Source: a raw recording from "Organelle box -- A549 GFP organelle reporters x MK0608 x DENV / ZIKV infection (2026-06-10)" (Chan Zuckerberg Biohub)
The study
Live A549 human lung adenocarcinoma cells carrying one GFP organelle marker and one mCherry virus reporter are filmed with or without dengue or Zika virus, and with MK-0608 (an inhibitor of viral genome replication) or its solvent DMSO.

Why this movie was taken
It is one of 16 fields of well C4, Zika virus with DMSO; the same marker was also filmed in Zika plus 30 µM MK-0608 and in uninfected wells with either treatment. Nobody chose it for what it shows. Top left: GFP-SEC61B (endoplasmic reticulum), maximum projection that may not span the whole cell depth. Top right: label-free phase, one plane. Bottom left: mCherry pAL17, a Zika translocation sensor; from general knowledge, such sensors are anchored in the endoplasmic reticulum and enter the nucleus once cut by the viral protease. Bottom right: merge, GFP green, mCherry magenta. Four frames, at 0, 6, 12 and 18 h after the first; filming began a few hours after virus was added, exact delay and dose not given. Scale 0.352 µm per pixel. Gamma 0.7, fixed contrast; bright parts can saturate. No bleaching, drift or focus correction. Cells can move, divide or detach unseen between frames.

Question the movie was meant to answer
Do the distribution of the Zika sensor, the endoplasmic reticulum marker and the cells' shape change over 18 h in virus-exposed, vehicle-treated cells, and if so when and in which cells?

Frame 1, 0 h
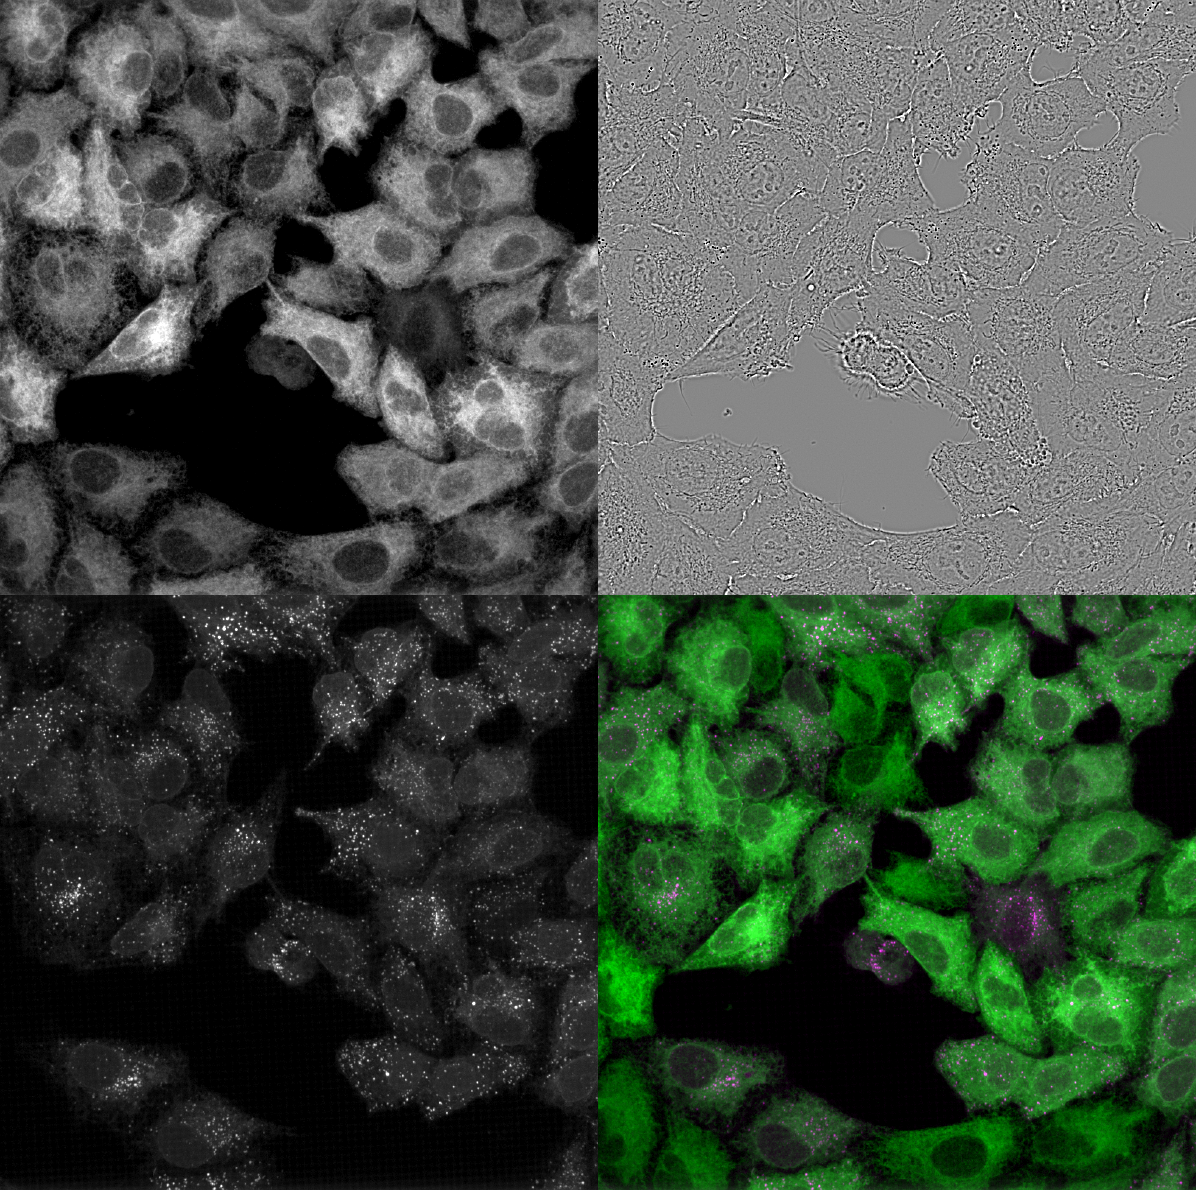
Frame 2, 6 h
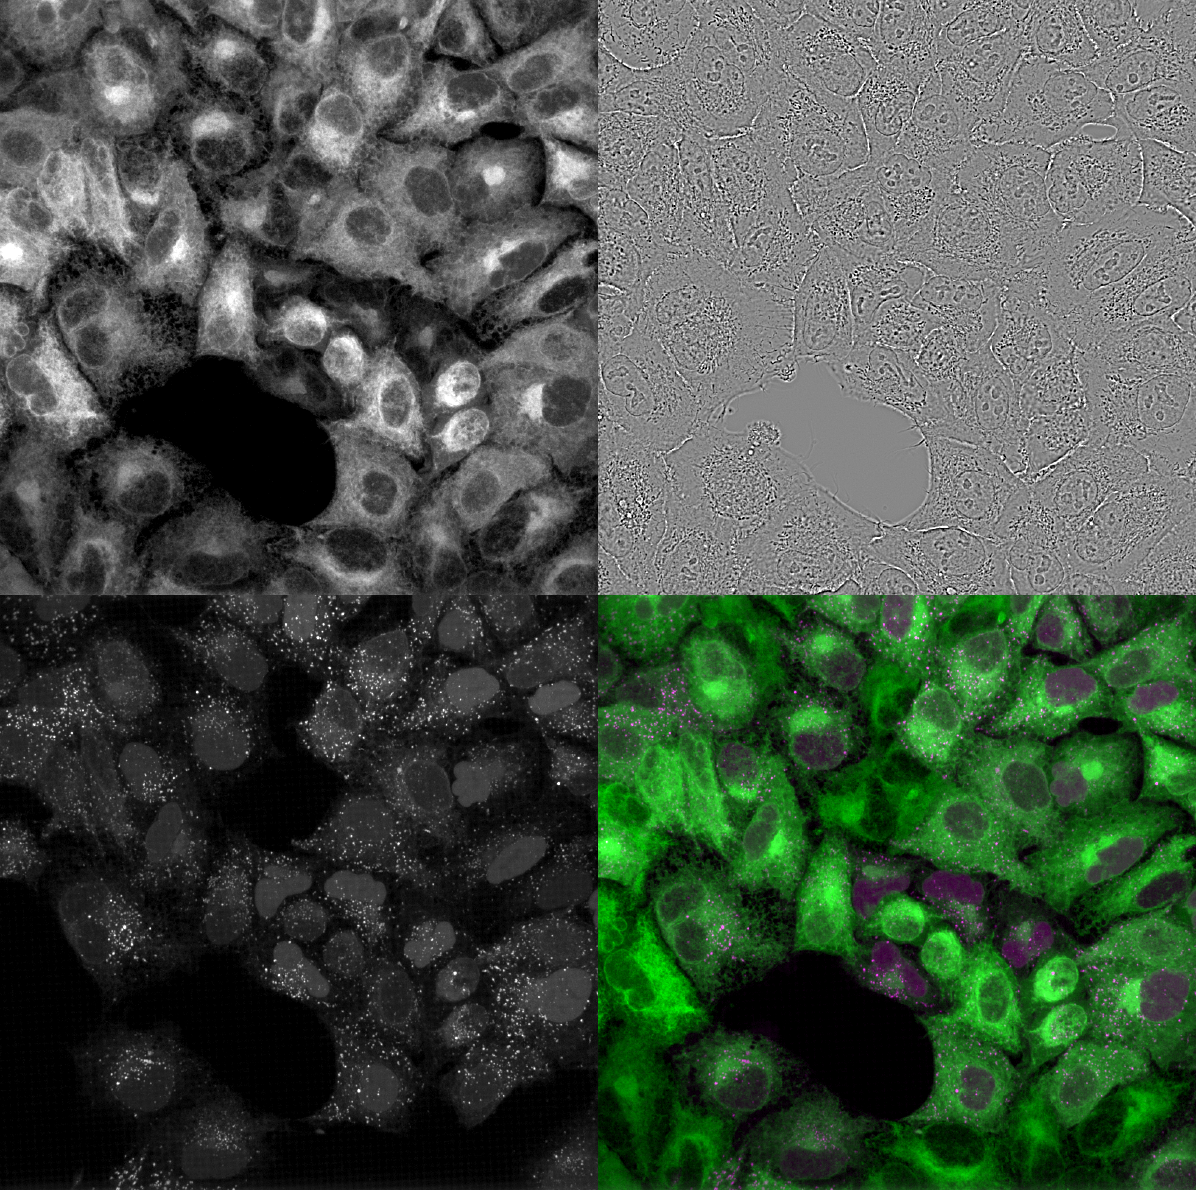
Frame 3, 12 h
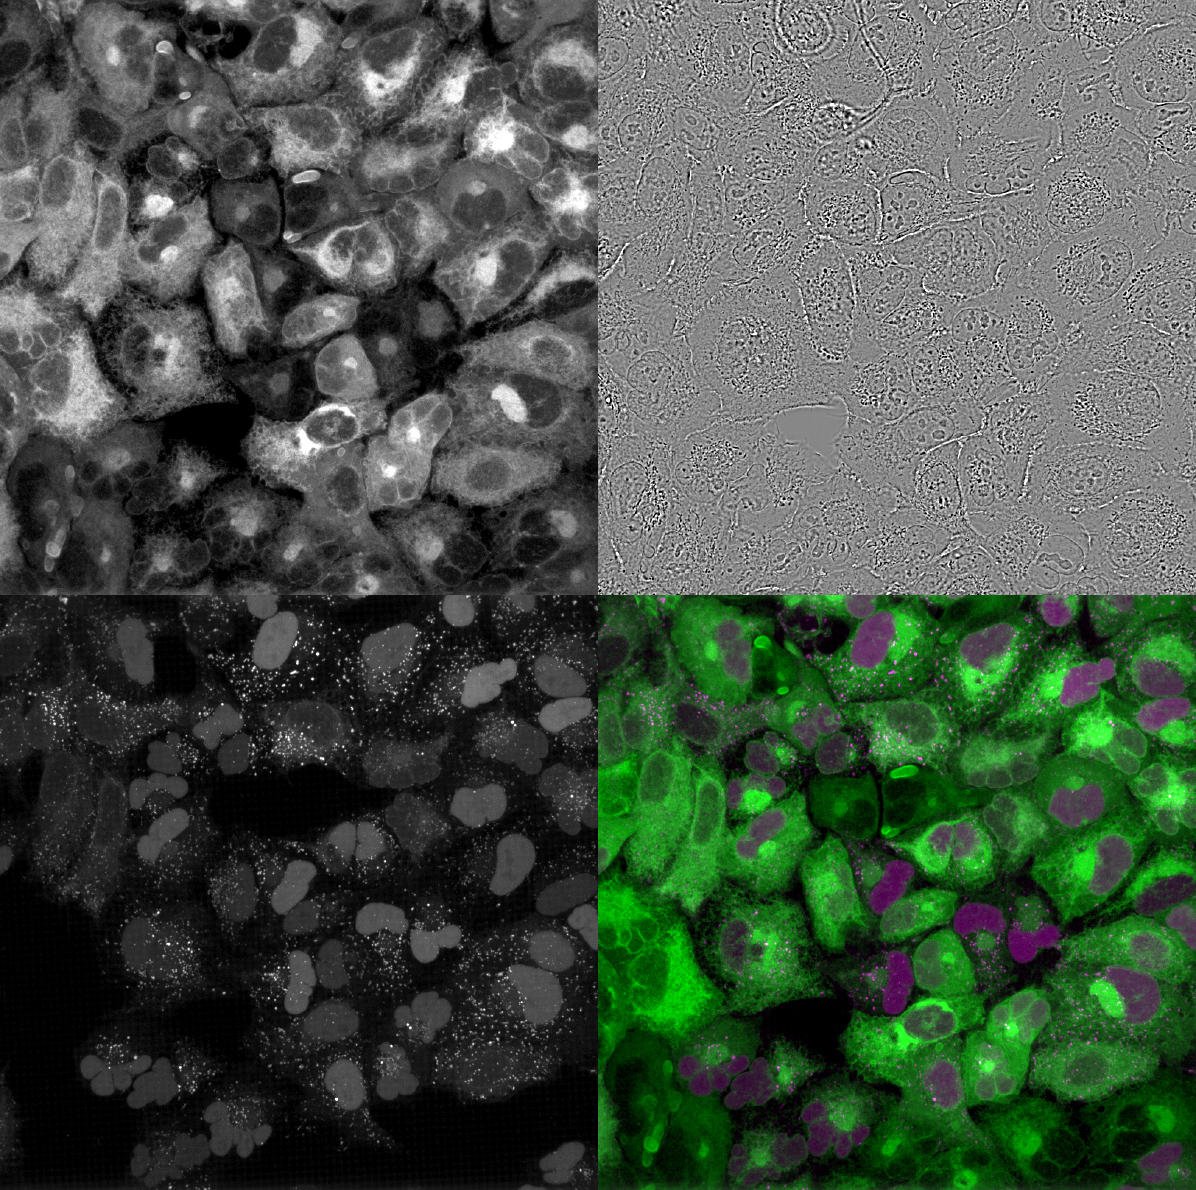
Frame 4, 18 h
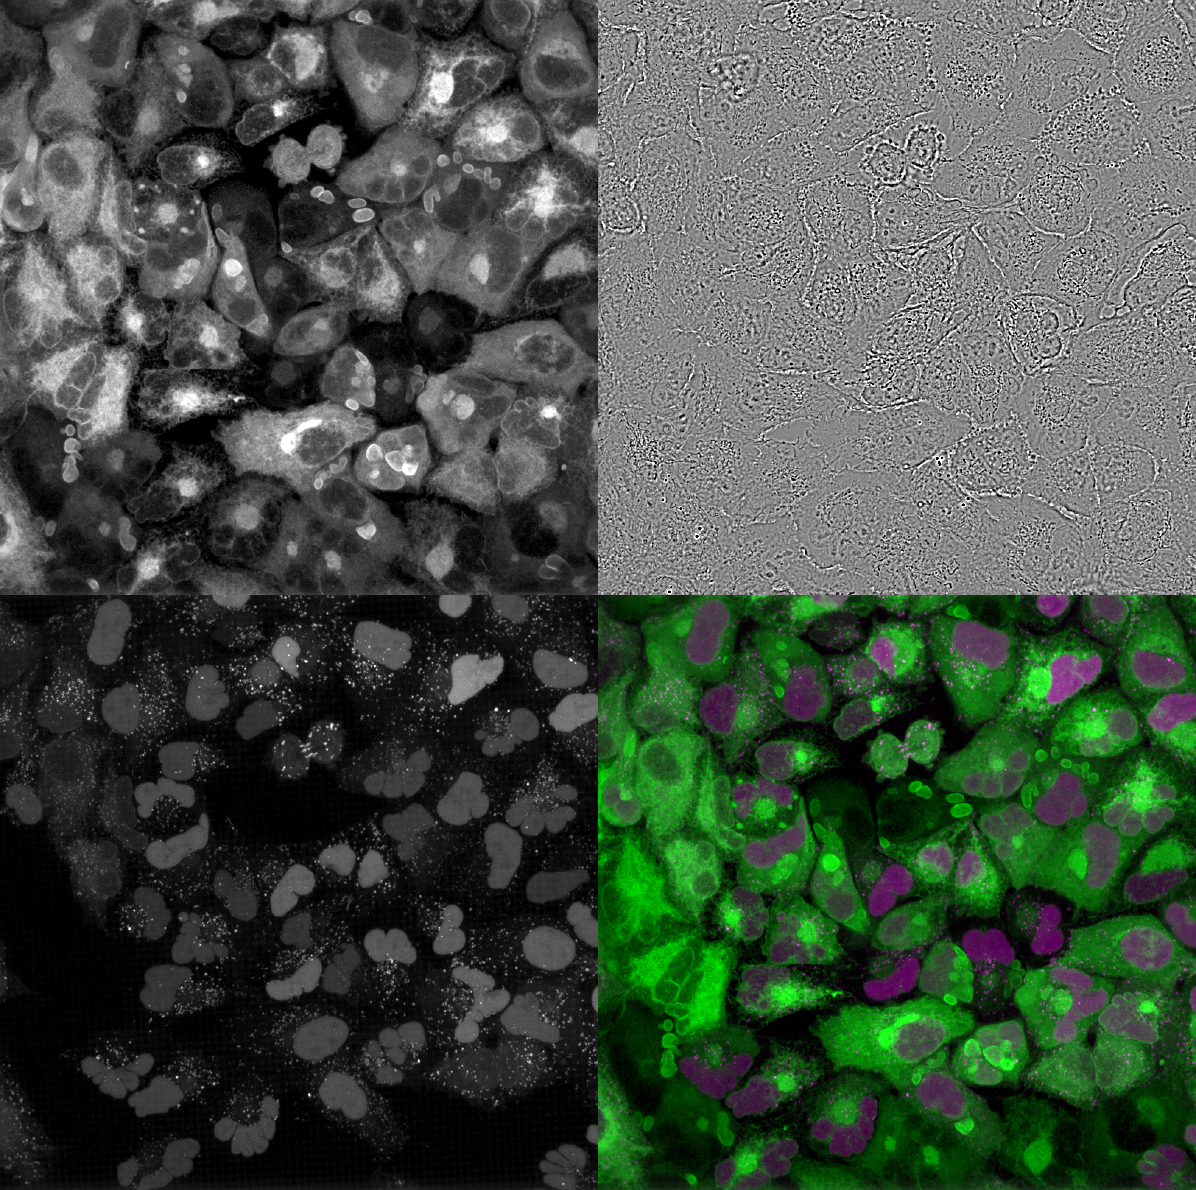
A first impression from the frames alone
Nuclei become lobed rosettes around a compact central ER mass. Most nuclei are oval at 0 h. Dented nuclei appear beside dense SEC61B masses at 6 h, and by 12 to 18 h several are petal-like sets of lobes, each rimmed by SEC61B, around one compact mass. The geometry suggests that the mass, or the microtubule and vimentin system gathering it, pulls on or indents the nucleus. Lobed nuclei without a mass exist at 0 h and in lagging cells, so only the mass-centred form looks infection-linked. Failed mitosis remains an alternative.

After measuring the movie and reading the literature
Zika-infected nuclei fold into petals around gathered membrane
In one well of Zika-infected lung cells, about one nucleus in six had folded by 18 h into several petal-like lobes around a compact ball of endoplasmic reticulum, a shape that was rare in the few uninfected and drug-treated fields checked.

What cannot be settled comes first. No DNA, lamin, centrosome or viral-protein label was filmed, frames are 6 h apart and each condition is one well. Cause, force and cell-cycle history are therefore inferred.

The shape is real. Oval nuclei at 0 h give way to nuclei dented beside a bright patch of endoplasmic reticulum at 6 h, and by 12 to 18 h a subset are fans or rings of petals around one compact ER mass. The sensor inside them shows the same lobes. Maximum projection could exaggerate masses or merge stacked lobes, but it would not readily give matching lobes in the sensor channel or the difference from identically processed controls.

It is linked to infection but not exclusive to it. In shuffled tiles I scored rosettes in 22 of about 133 nuclei from two infected, untreated fields, 3 of about 130 from two uninfected fields and 1 of about 74 from one MK-0608 field. Scoring was only partly blind. Simple lobing persists under the drug: 4 of 12 well-filled nuclei, against 47 of 105 without it.

The mass and dent go together. SEC61B was brighter beside the largest dent in 57 of 65 lobed nuclei (25/25 at 12 h, 32/40 at 18 h). But dents of smoother nuclei also face bright ER (18/22 and 11/17), and a stronger mass predicts lobing only weakly (rho -0.29 and -0.25; 26/53 against 21/52 lobed at 18 h). Median nuclear solidity did not fall between 12 and 18 h in two of three fields. So the mass is not sufficient, and ER may fill hollows formed for other reasons.

Failed division is unlikely to explain most cases. Two probable tracks pass from oval to dented to lobed with roughly constant area, and lobed nuclei are not significantly larger (1595 against 1402 px, p=0.28). Projected area is not DNA content, and 6 of 47 lobed nuclei are large enough to leave room for exceptions.

The nearest paper opened, PMC8699624, reports Zika's compact ER compartment with the centrosome at its core and a bean-shaped nucleus. In A549 cells Zika clusters sit at the organising centre in a vimentin cage (PMC13288479), and vimentin can lobulate cancer nuclei (PMC11647624). Against a microtubule account, ER-cluster movement was microtubule-independent in one study (PMC10754076). What remains new is the multilobed form and its apparent order in two cells: a stronger version of a known distortion, with the mechanism untested. No paper accompanies the record.

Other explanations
1. Failed mitosis or multinucleation. For: 6 h gaps; binucleate cells; a paired rounded cell at 18 h; 6/47 lobed nuclei are large. Against: 2 probable tracks keep area; lobed v smooth area p=0.28. Projected area is not DNA content. 15% for most rosettes, likely for a few.
2. Pre-existing A549 polymorphism. For: 3/130 uninfected, lobed nuclei at 0 h, 4/12 filled nuclei lobed with MK-0608. Against: 22/133 infected and the tracks. 7% as the full account; explains some cells.
3. Aggresome response or generic stress. For: Zika and WNV in A549 form MTOC-centred aggresome-like clusters caged by vimentin (PMC13288479); late ringed GFP bodies and rounding show damage. Against simple apoptosis: lobes keep even fill and smooth outline for at least 6 h in the 2 tracks. The aggresome form overlaps the best explanation. 20% independently of the replication compartment.
4. ER merely collects in hollows formed for other reasons (softened lamina, crowding). For: smoother dents face ER as well; weak mass-lobing correlation. Against: mass and shallow dent precede lobes in both tracks. 30%; compatible with infection as the trigger.
5. Projection or display artefact. GFP is a maximum projection, so overlap could exaggerate a mass or merge stacked lobes, and could place a mass above the nucleus in a dent. It does not readily explain matching lobes in the mCherry fill, or the difference from equally processed uninfected fields. Four frames cannot invent lobes but can hide division. 4%.

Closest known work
Nearest, passages opened: PMC8699624. Zika in SNB19 cells; ER becomes a compact viroplasm by 24 h, centrosome at its core, nucleus 'typically distorted into a concave bean-like shape'. Same: mass, position, dent. Left as new: repeated petal-like lobes rather than one concavity, their order in single live cells (2 probable tracks), and rarity in one MK-0608 field.
PMC13288479 (passages opened): Zika and WNV in A549; ER and replication sites gather at the MTOC in a vimentin cage; no lobing in passages read.
PMC10754076 (passages opened): live Zika ER clusters converge beside the nucleus independently of microtubules; no lobing in passages read; weakens the microtubule account.
PMC11647624 (passages opened): vimentin at concavities causes crumpled and lobulated nuclei in uninfected cancer cells.
PMC10766649 (passages opened): SUN2 and cytoskeleton in flavivirus infection; no nuclear-shape statement returned.
PMC13517270 (opened): no match for shape words. PMC7381349 (opened): no lobing found.
Abstract only: PMC8019731 (microtubule- and dynein-dependent neutrophil hypersegmentation with H. pylori); PMC3447744 (cytomegalovirus kidney-shaped nucleus).

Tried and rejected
Segmentations of checks captured reporter puncta; no automatic infected-v-uninfected shape comparison was possible because uninfected nuclei are not filled. A check's angle test (only slightly above chance) was replaced because the brightest pixel was often a neighbour or ringed body. A check failed at 0 and 6 h and was replaced by hand ellipses; the dent test crashed in a check and ran in 33, then by time, field and smooth-nucleus control in 38.
Tests the claim needs and that could not be run: frequent imaging with DNA, lamin and centrosome labels; viral-protein label; cytoskeletal perturbation; independent blind scorer; replicate wells. Searches found no direct report of multilobed flavivirus-infected nuclei; the index holds open papers' titles and abstracts only.

